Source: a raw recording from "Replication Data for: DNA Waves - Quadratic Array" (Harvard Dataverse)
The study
Cell-free polymer physics. Purified, fluorescently stained DNA solutions are driven by pressure through a square array of fixed micropillars and filmed. DNA length (1 to about 166 kbp), concentration, buffer and pressure vary between recordings. Nothing is alive or enzymatically active.

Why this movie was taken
It is one of many recordings in that collection and was not chosen for what it shows. Here: phage lambda DNA (48.5 kbp), 50 ng/uL in sucrose solution (sucrose level and buffer unknown), nominal pressure 2000 mbar (switching times unknown), mid-array (inferred from file name). Single-panel widefield fluorescence, 10x. Grey is DNA-bound dye (YOYO-1 per the paper); brightness roughly follows local DNA amount and illumination. Pillars (pitch about 18 µm) and walls are dark. Single molecules are not resolved. About 1.60 µm/pixel (inferred). 225 consecutive raw frames, 21.0 ms apart, 19 ms exposure, 27.62 to 32.33 s into a 60 s recording, so start-up is not shown. Fixed contrast, gamma 0.8; brightness is not comparable between movies. Flow direction along the channel is not recorded, and fluid can pass several pillars between frames, so apparent motion may mislead.

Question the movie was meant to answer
How is DNA fluorescence distributed across the array under this pressure, and does the distribution change over time?

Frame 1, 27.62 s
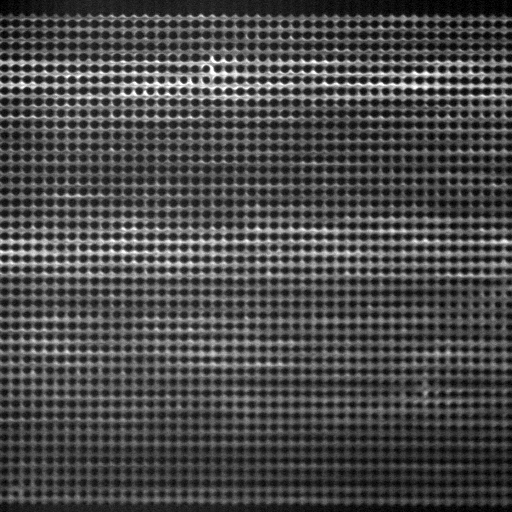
The system is a solution of phage lambda DNA, long flexible coils that pressure drives through a square lattice of fixed posts. At rest, each molecule coils to roughly a micrometre, although its contour is about 16 µm, close to the post spacing. At 50 ng/µL, neighbouring coils lie close but are probably not fully overlapping: related work puts 400 µg/mL lambda DNA at about four times its overlap concentration, so this sample would sit near half of it, depending on salt (PMC10893274). Flow through the gaps stretches the molecules, and they recoil by thermal motion, more slowly if sucrose makes the solvent viscous. When stretching outpaces relaxation, elastic stress can build up and redirect the flow. In square post arrays at higher DNA concentration, this produced regular travelling waves (PMC10893274). The recording tests whether DNA stays evenly mixed here, and whether any pattern persists.

At this moment the DNA is already uneven. It is enriched in lanes along the post rows, grouped mainly into one strong band nearer one side wall and another near mid-channel, with DNA-poorer rows between. Scalloped bright edges suggest that DNA-rich streams follow the post contours, although motion during the exposure may exaggerate their continuity. DNA also brightly outlines one post in the stronger band, perhaps as a snagged tangle. No regular wave is evident. The dimming toward the opposite wall may be uneven illumination, and one frame cannot show flow direction or stability.

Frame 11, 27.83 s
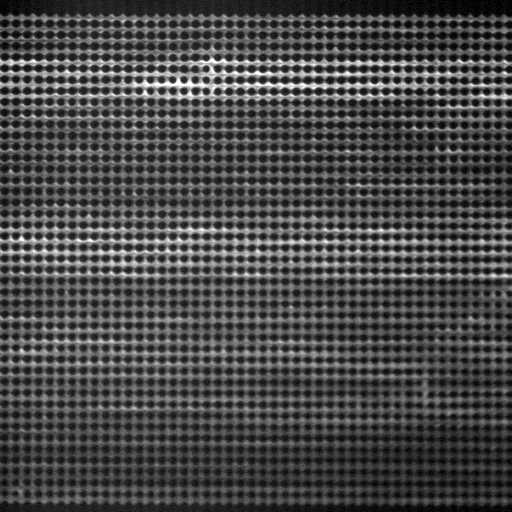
The DNA is being carried through the lattice while the larger concentration pattern holds. The two DNA-rich bands stay on the same rows, but the streaks composing them rearrange within tens of milliseconds, so the bands are continually refilled rather than made of stationary molecules. In the mid-channel band, successive short streaks seem to drift the same way along the rows, about two post spacings per frame (roughly 2 mm/s), though identical posts and sparse sampling could alias this. Beside the stronger band, the end of a new streak creeps the same way more slowly, suggesting DNA does not travel uniformly.

The bright deposit at the single post stays put, and a fainter one farther along the array does too, supporting snagged DNA. The bright post's outline weakens while scalloped DNA beside it brightens in neighbouring gaps. If the drift is real, those scallops lie downstream, perhaps a wake of slowed or tethered DNA. Elastic stress may help maintain the lanes, but stable inflow differences or obstruction could too. No regular travelling wave is evident.

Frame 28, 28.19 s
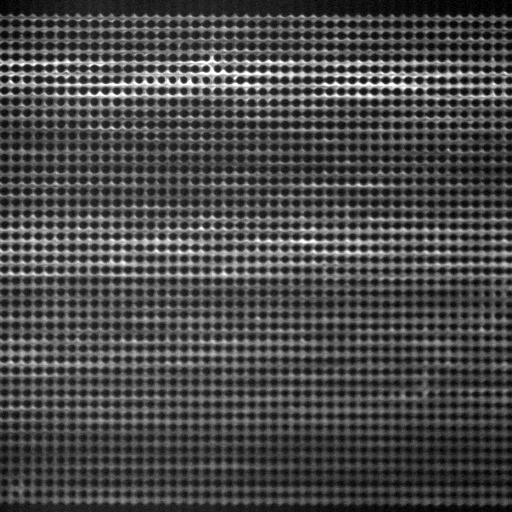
The DNA-rich packets are being carried along single rows almost intact, which makes the drift suggested earlier more convincing. In the DNA-poor rows between the bands, isolated streaks can be followed for several steps. Each advances about six posts in 63 ms (roughly 1.7 mm/s), all in the same direction, and aliasing is less likely because the streaks stand alone. One spans about six posts, far longer than a single lambda contour, so it must hold many molecules, and it hardly spreads between rows as it travels.

The streak that crept beside the stronger band now runs: its front speeds up to about 1.4 mm/s as its DNA leaves the individual posts and becomes a smooth thread. On the next row, DNA soon outlines several neighbouring posts in turn and advances at only about 0.4 mm/s. DNA therefore seems to be held beside posts for a while and then drawn off into the stream.

The stronger band also receives dense stretches separated by weaker gaps, yet stays on the same rows. The deposit and its downstream scallops persist through this traffic while their brightness fluctuates, consistent with snagged DNA and a wake. Uneven supply upstream could explain the pulses as well as elastic effects could; no regular wave has appeared.

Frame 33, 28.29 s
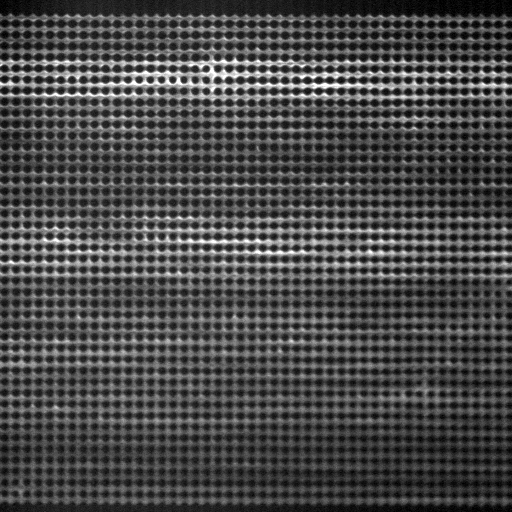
DNA moves in two ways at once: most of it streams past while some waits between posts. An isolated streak in the DNA-poor zone and another at the edge of the mid-channel band move about eight to ten posts in 105 ms (roughly 1.4–1.7 mm/s). The dense streaks inside that band travel in the same direction at about 1.5–2 mm/s, so crowded DNA is not clearly slower than dilute DNA; the changing shape of their leading ends makes single-edge speeds uncertain.

Ahead of the dense pair, DNA now brightens several gaps between posts and stays there for at least 80 ms, long enough for the neighbouring stream to pass several posts. It resembles the scallops downstream of the snagged deposit. This DNA is probably held in slow fluid sheltered by posts, or in small elastic vortices; in other square arrays, DNA collects in such vortices in the gaps between posts and is then shed (PMC10893274). Both deposits and both bands persist, without a regular wave.

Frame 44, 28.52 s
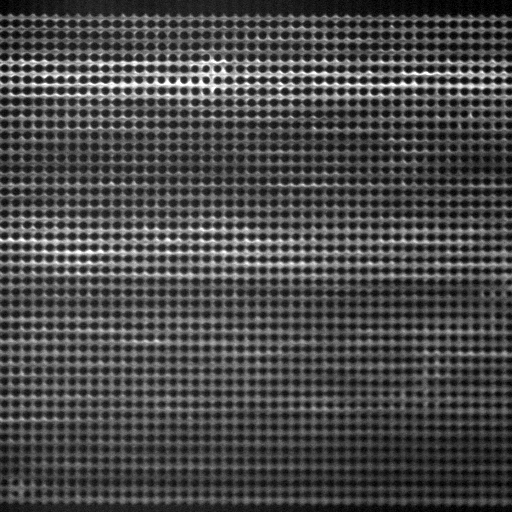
The mid-channel band is again being flushed and refilled. The leading end of its dense streak runs about nine posts along its row in roughly 85 ms (near 2 mm/s), and later streaks on neighbouring rows follow at similar speed. The DNA held in the gaps ahead is gone about 80 ms into this interval, as the dense streak reaches those posts, so the gaps store DNA only briefly and exchange it with the stream. Adjacent rows fill in staggered order, giving the dense patch an oblique front. Elastic coupling between rows could cause this, but so could uneven supply; there is no repeat to call it a wave.

The snagged deposit behaves differently. DNA first rings its post, then bridges the rows beside it, while scalloped DNA persists in gaps just downstream, probably a tangle flexing and trapping passing molecules. The fainter deposit has dimmed and looks smeared across several rows, perhaps loosening, though changing flow around it would look similar.

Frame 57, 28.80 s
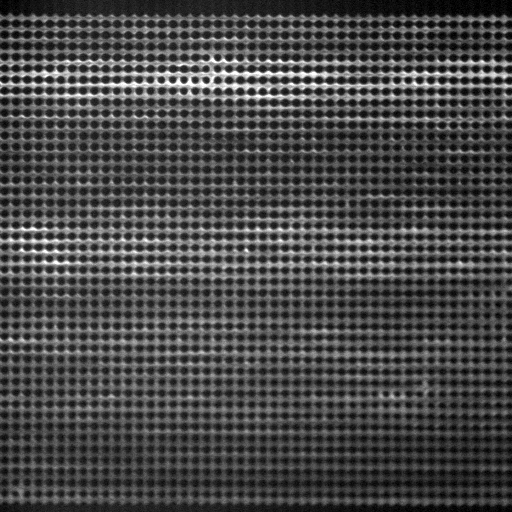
The DNA solution is moving at clearly different speeds in neighbouring parts of the array. In the DNA-poor zone, a pair of streaks on adjacent rows stays side by side while advancing only about six posts in 147 ms (roughly 0.75 mm/s). A dense streak at the edge of the stronger band covers about eleven posts in 84 ms, near 2.3 mm/s, in the same direction, though aliasing could still bias these values. Here the DNA-rich lane is the faster one, and the mid-channel band as a whole also outpaces the dilute rows between the bands (about 2.2 against 1.4 mm/s). Stretched, aligned coils may resist flow less (shear thinning), fluid may simply be diverted into those lanes, or DNA in the slow rows may be held repeatedly beside posts.

The mid-channel band empties and refills again, still without a regular beat.

The fainter deposit was probably not loosening: DNA is again sharp at the same posts, with scallops just downstream, repeating the pattern at the bright deposit. The bright deposit has thinned to a hook while its scallops persist, consistent with tethered DNA flexing above a sheltered wake.

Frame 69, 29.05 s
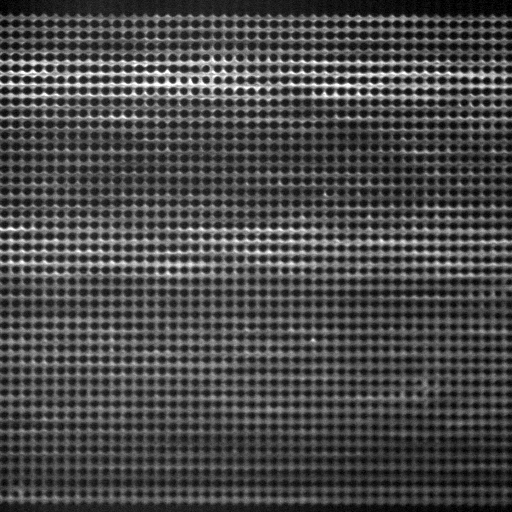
The DNA solution keeps advancing in discrete packets along the same rows, at speeds that do not simply follow DNA content. In the stronger band, the leading end of a dense scalloped stretch advances about eight posts in 84 ms (near 1.8 mm/s). A thin streak in the DNA-poor zone covers about ten posts in 126 ms, roughly 1.4 mm/s, in the same direction, and the rows between the bands move at that pace overall. Yet the dimmer rows toward the opposite wall run at about 2 mm/s, as fast as the mid-channel band. Slow flow is therefore a feature of the strip between the bands rather than of dilute rows in general.

A compact DNA speck near the mid-channel band moves only about one post per 42 ms (roughly 0.4 mm/s), resting at one post for a frame or two. It may be a clump repeatedly catching on posts, or DNA lagging in sheltered fluid.

At the fainter deposit, the anchored tuft persists while its downstream scallops fade and partly return, so the wake DNA probably exchanges with passing solution. The bright deposit again bridges rows. Both bands refill irregularly, without a repeating wave.

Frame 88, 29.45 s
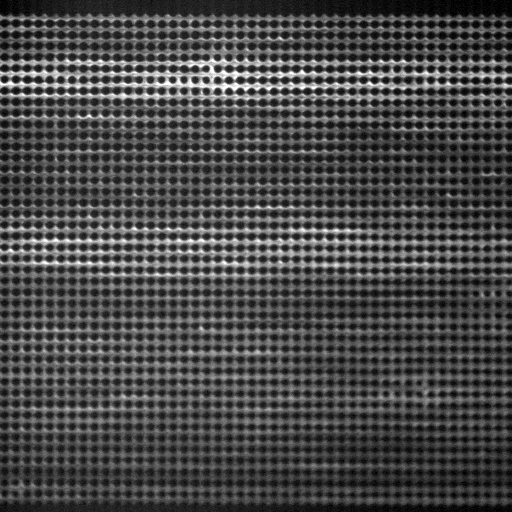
The DNA solution keeps being renewed within the same two bands, while some DNA stays held at fixed posts. In the dilute zone beside the mid-channel band, a bright streak advances about four to five posts in 63 ms (roughly 1.1–1.5 mm/s) in the established direction. Nearer the stronger band, thin DNA-rich threads now run along rows that were darker, so the dilute zone also receives pulses and its DNA content varies. The mid-channel band fades and rebuilds irregularly. The slow speck noted earlier cannot be followed with confidence through the interval, so its identity as a catching clump stays unproven.

At the bright deposit, DNA shifts between a hook and bridges across rows while its downstream scallops persist. Similar bright gaps stay fixed just beyond the mid-channel band at the upstream edge of the view, perhaps the wake of another snag outside it; a faint fixed spot near the opposite wall may be a small deposit. Trapping therefore may not need a DNA-rich lane. No regular wave has appeared.

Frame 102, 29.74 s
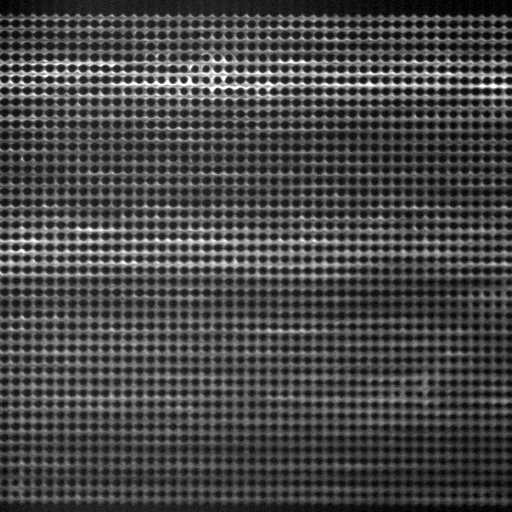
The snagged DNA in the stronger band now affects a wider part of the lattice. It bridged rows around one post; over roughly the last 100 ms DNA has also come to outline posts in the row nearer the side wall, while the bridges shift and scalloped gaps persist downstream. The tangle may be catching passing coils, or its free strands may be swinging onto neighbouring posts; brightness alone cannot separate accumulation from rearrangement. The fainter deposit goes the other way, blurring into a weak cross-row smear with dimmer scallops. Since it sharpened again after an earlier smear, detachment should not be inferred.

Free DNA continues past at familiar speeds. On the dilute side of the mid-channel band, what appears to be one streak advances about 14 posts in 190 ms (roughly 1.4 mm/s) in the established direction. Mid-channel, the dense streaks move on and leave the upstream half weaker, another irregular pulse. Both bands keep their rows, without a regular wave.

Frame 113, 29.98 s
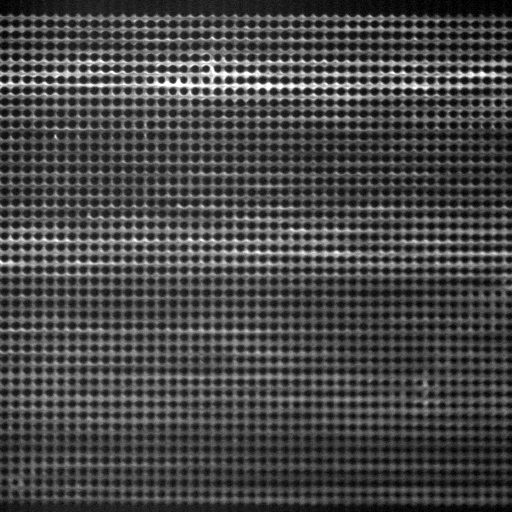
The broader spread of the snagged DNA reverses. After bridging several rows, the tangle is again mostly a hook on one post, with little DNA left on the posts nearer the side wall. The earlier widening was therefore not lasting capture of passing coils. Tethered strands may have swung between posts, or DNA may have collected beside posts and been released; in other square arrays, DNA builds up in vortices between posts and is shed in cycles without any tether (PMC10893274). Dense scallops remain just downstream. The fainter deposit also blurs and sharpens again, ending as a compact tuft, while a faint ring persists near the opposite wall, supporting a small deposit there.

Free DNA keeps flowing past. One dense packet in the stronger band moves about ten posts in 84 ms (near 2 mm/s). At the upstream edge of the view, just beyond this band, DNA begins to outline posts over several rows and stays for roughly 90 ms. This could be slowed DNA behind an unseen snag, or a lateral disturbance in the flow. Both bands hold their rows, without a regular wave.

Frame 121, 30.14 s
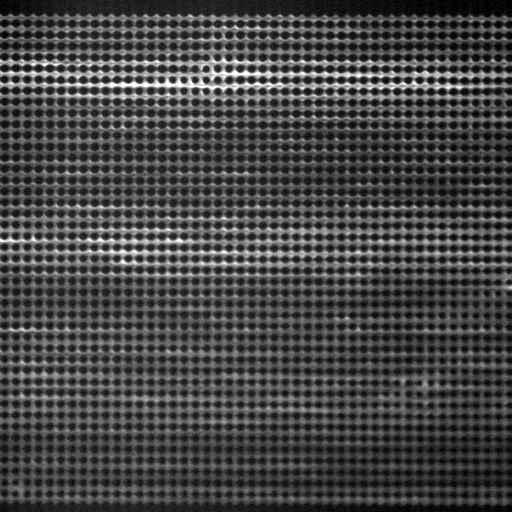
The snagged DNA goes through another spread-and-recover cycle. At the bright deposit the hook first blurs into a bridge across rows, then DNA rings the post again while faint scallops outline posts several rows toward the side wall, much like the earlier spread that reversed. This repetition argues again against lasting capture of passing coils. It fits tethered strands swinging as the local flow shifts, and equally DNA collecting beside posts and being shed. The scallops downstream weaken but do not vanish. The fainter deposit keeps its tuft while DNA outlines posts about two spacings downstream.

Just beyond the mid-channel band, a compact bright spot comes into view at the upstream edge and stays for about 100 ms, supporting the earlier guess that a snag lies there. DNA outlining posts beside the stronger band at that edge has mostly faded, so it was probably a passing disturbance.

Mid-channel, dense streaks move downstream and new ones rebuild the band on the same rows, still without a regular wave.

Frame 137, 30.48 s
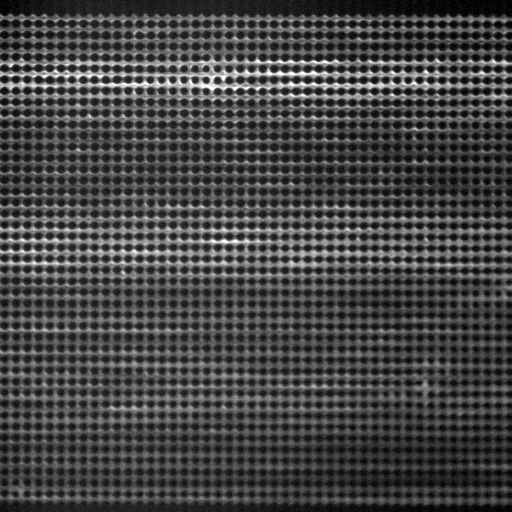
The solution flushes and refills the mid-channel band again while its three strongest snag sites stay occupied. Dense streaks on neighbouring rows leave at apparently different speeds. One covers about eight posts in 63 ms (near 2.3 mm/s), while the next row's front advances about three in 42 ms (roughly 1.3 mm/s). The band then fades and evens out before a short dense streak appears farther upstream, so supply still comes in irregular pulses.

In the dilute rows beside the stronger band, held DNA is released in plain view. It first outlines about four neighbouring posts on one row while its front creeps at under 1 mm/s. Over roughly 60 ms it then slides off these posts into one smooth streak about five posts long on the same row. The posts thus retain DNA briefly, in sheltered fluid or small elastic vortices, and the stream draws it out as a multi-molecule thread; this is one local source of the streaks.

The bright tangle shifts from ringing its post to a compact bridge between rows, with its downstream scallops still present. The fainter tuft blurs and sharpens again. The upstream-edge spot becomes diffuse but does not vanish, consistent with a snag there. No regular wave appears.

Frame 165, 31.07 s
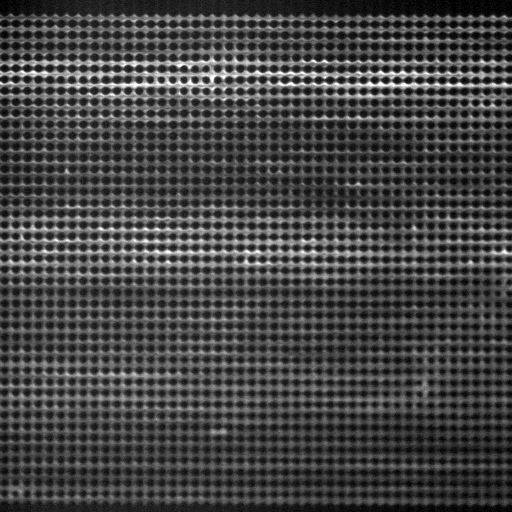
A compact, DNA-dense clump travels through the dilute zone between the fainter deposit and the opposite wall, giving the cleanest single-object track so far. It covers about 20 posts along one row in roughly 0.3 s, near 1.2 mm/s, in the established direction. It stays only one to two spacings long, unlike the drawn-out streaks. It is probably many molecules held together by entanglement, which flow has not pulled apart and posts have not visibly snagged.

Between the two DNA-rich bands, a DNA-poor pocket several rows wide appears near the upstream edge, moves downstream at roughly 1–2 mm/s, and weakens the edge of the mid-channel band. Thin streaks refill the rows behind it. This cross-row change could be an elastic disturbance or simply a parcel of dilute inflow; one passage does not make a wave.

The bright tangle goes on alternating between hook, ring and bridge, while the fainter tuft and the upstream-edge snag stay anchored. Both bands persist.

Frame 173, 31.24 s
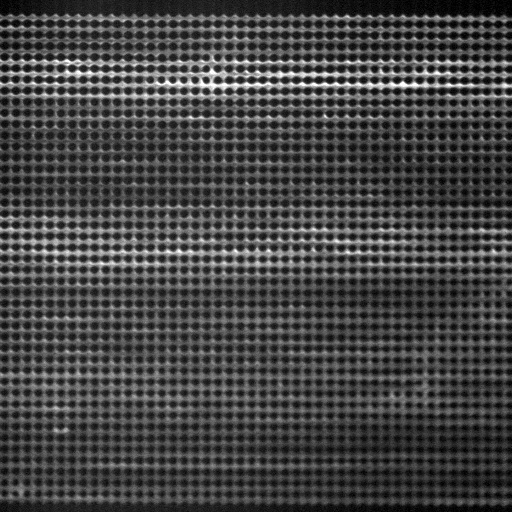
The dense clump survives its trip through the dilute rows: it travels about 14 more posts along the same row in 168 ms, near 1.5 mm/s, so it has sped up rather than moving steadily. It still lags the row beside it, on the side nearer the opposite wall, where DNA moves at about 2.3 mm/s, which suggests drag or brief contacts at posts. It ends curved around one side of a post but is not seen to stop, suggesting a cohesive yet deformable tangle.

Smaller DNA specks do pause. In the DNA-poor zone, one stays at the same post for about 42 ms and is gone 42 ms later; another holds for at least 21 ms, and a similar speck later sits one post downstream. These are probably brief catches followed by release, although successive arrivals could mimic them.

The dilute pocket moves downstream and fades as streaks refill the mid-channel band's edge, while another dilute patch appears upstream. Two passages hint at recurrence, but irregular inflow fits too.

The bright tangle ends as a cross-row bridge, with its downstream scallops intact; DNA near the fainter tuft again outlines posts downstream. Both bands persist.

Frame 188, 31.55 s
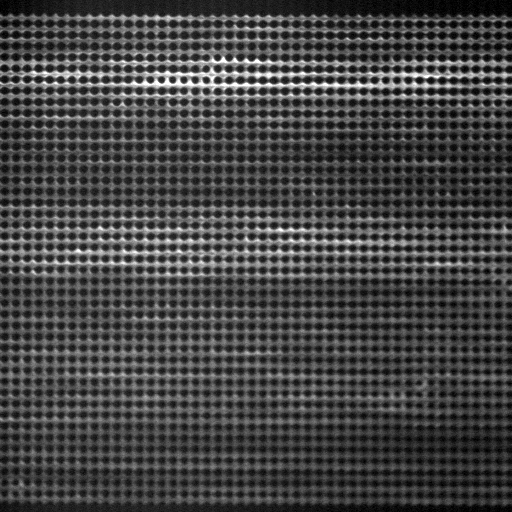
The snagged DNA is now associated with DNA held upstream of it as well as in its wake. Over roughly the last 150 ms, scalloped DNA builds up in the row just toward the side wall, starting at the tangle and extending about four posts against the flow, while the dense downstream scallops remain. Passing coils may be backing up or catching behind the obstruction, or collecting in elastic vortices, which in other post arrays form on the upstream side of posts and gather DNA before shedding it (PMC10893274). Free strands would be expected to trail downstream, so swinging tethers explain this part less well. Earlier spreading reversed, so lasting growth cannot be inferred.

The dense clump did not snag on the post it curved around: it moves on nearly four posts in 42 ms (near 1.6 mm/s) and then leaves the view.

The fainter tuft tightens from a cross-row smear into a hook. At the upstream edge, the spot beyond the mid-channel band brightens for about 100 ms and then fades, again consistent with a snag there. The mid-channel band refills unevenly, thinner upstream, without a regular wave.

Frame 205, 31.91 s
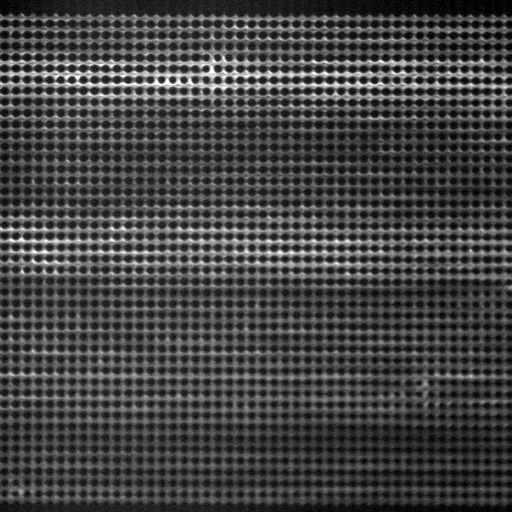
The DNA held upstream of the bright tangle does not accumulate. Its scallops shorten from about four posts to one or two within roughly 130 ms, partly return, then shorten again, while the tangle remains a cross-row bridge and its downstream scallops persist. The earlier extension was therefore probably a temporary backup or catch that the flow cleared, not lasting growth.

Mid-channel, a DNA-poor stretch is followed by dense streaks arriving from upstream; the leading end of one covers about six posts in 63 ms (near 1.6 mm/s). Later the band's upstream part weakens again, so supply stays pulsed without a regular wave.

In the DNA-poor zone, a compact speck advances about ten posts along one row in 105 ms (near 1.7 mm/s), whereas DNA outlining posts on the next row barely shifts at first, then appears progressively downstream. That is probably a brief catch and release.

In the stronger band, DNA outlines posts upstream of the tangle for up to about 170 ms, possibly a new weak snag. The fainter tuft spreads across rows again but stays anchored.

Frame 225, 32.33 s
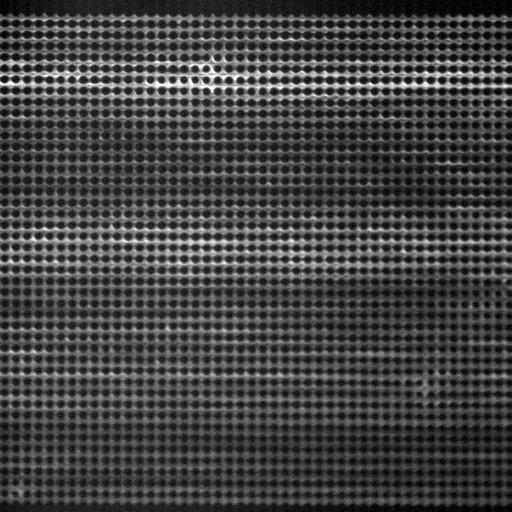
The DNA solution is renewed again while its uneven layout survives. In the dilute rows between the bands, one streak seems to advance about nine posts in 84 ms (roughly 1.9 mm/s) in the established direction, and new ones enter upstream. The stronger band ends with a nearly continuous stream upstream of the tangle, while the mid-channel band evens out.

The tangle shifts from a bridge to rings around neighbouring posts, with scallops on both sides, another rearrangement rather than proven growth. The possible new weak snag upstream has cleared. The fainter tuft dims, then sharpens in place; the upstream-edge spot and the deposit near the opposite wall remain.

Freely moving DNA in most rows has travelled at about 1.7–2.3 mm/s, so solution crosses this view in about 0.4–0.5 s and the lanes outlasted roughly ten or more replacements over the recording. Something must keep re-imposing them: probably uneven inflow or upstream obstruction, perhaps reinforced by elastic stress. Pulses are irregular, and no regular wave was resolved.

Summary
Pressure drives a solution of lambda DNA through a lattice of fixed posts. Flow can stretch the coils between posts, and slow recoil can store elastic stress. Throughout 27.62–32.33 s, the DNA stays unevenly distributed, concentrated in two bands along the rows. Most rows carry DNA at about 1.7–2.3 mm/s, so the solution in view was replaced roughly ten times or more while the bands kept their rows. Speed does not follow DNA content: the dilute strip between the bands is often slower, while the dim rows toward the opposite wall are as fast as the bands.

Some DNA waits between posts. It creeps at about 0.4–0.9 mm/s, and gap brightness loses most of its memory within about 0.1 s. Some held DNA is then drawn off as a streak, as beside the stronger band at 27.83–27.9 and 30.4–30.5 s.

Other DNA stays fixed. A bright tangle in the stronger band shifts between hook, ring and bridge, spreads at 29.74 s, recovers by 29.98 s, and is held in place to the end. A fainter tuft also remains, with DNA outlining posts usually downstream of it but on its inflow side at 27.62 and 32.33 s; spots near the upstream edge and opposite wall recur. A compact clump crosses the dilute rows from about 30.7 to 31.3 s without visibly snagging.

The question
The movie answers this partly. DNA is concentrated in one strong band near a side wall and another near mid-channel, with dilute rows between. The broad distribution hardly changes over 4.7 s: the bands stay about 1.5 and 1.3 times the average row brightness, although overall brightness falls by about 8%, perhaps partly from the lamp. Local DNA content fluctuates within tens of milliseconds, as the mid-channel band shows at 28.52, 29.74 and 31.07 s. No regular travelling wave was resolved; a 5% oscillation at 3 Hz added to the data would have stood out. Regular waves were reported for lambda DNA near four times its overlap concentration (PMC10893274); this sample is probably near half of it.

The movie cannot show how the bands formed, because start-up and the inlet are absent. Without a pressure or polymer-free comparison, elastic stress cannot be separated from uneven inflow. Brightness toward the walls may partly reflect illumination.

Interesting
1. DNA is held beside posts, upstream of snags as well as downstream, and then released. In other post arrays, DNA collects in elastic vortices between posts and is shed (PMC10893274); simple sheltered fluid or brief hooking could look similar here. The hold and release are clear, their cause uncertain. Tracer beads with faster imaging would reveal vortices, and dye-free solution pushed in afterward would separate tethered from exchangeable DNA.

2. A compact clump travels over 40 posts at about 1.4 mm/s on average, varying between roughly 1.0 and 1.7 mm/s, while DNA on the next row toward the opposite wall moves at about 2.3 mm/s. It probably drags on or touches posts. Its apparent length of one to two spacings is close to the expected exposure smear, so the object may be much smaller. An entangled aggregate is plausible; debris carrying dye is possible. Millisecond exposures, filtration and nuclease treatment would test this.

3. The stronger band already exists upstream of its tangle, so that tangle alone cannot explain it; the lane may instead have fed the tangle. I am confident of the order in space, not of cause. Imaging from start-up at the inlet, then reversing flow or changing arrays, would show whether lanes follow the inlet, snags or flow.

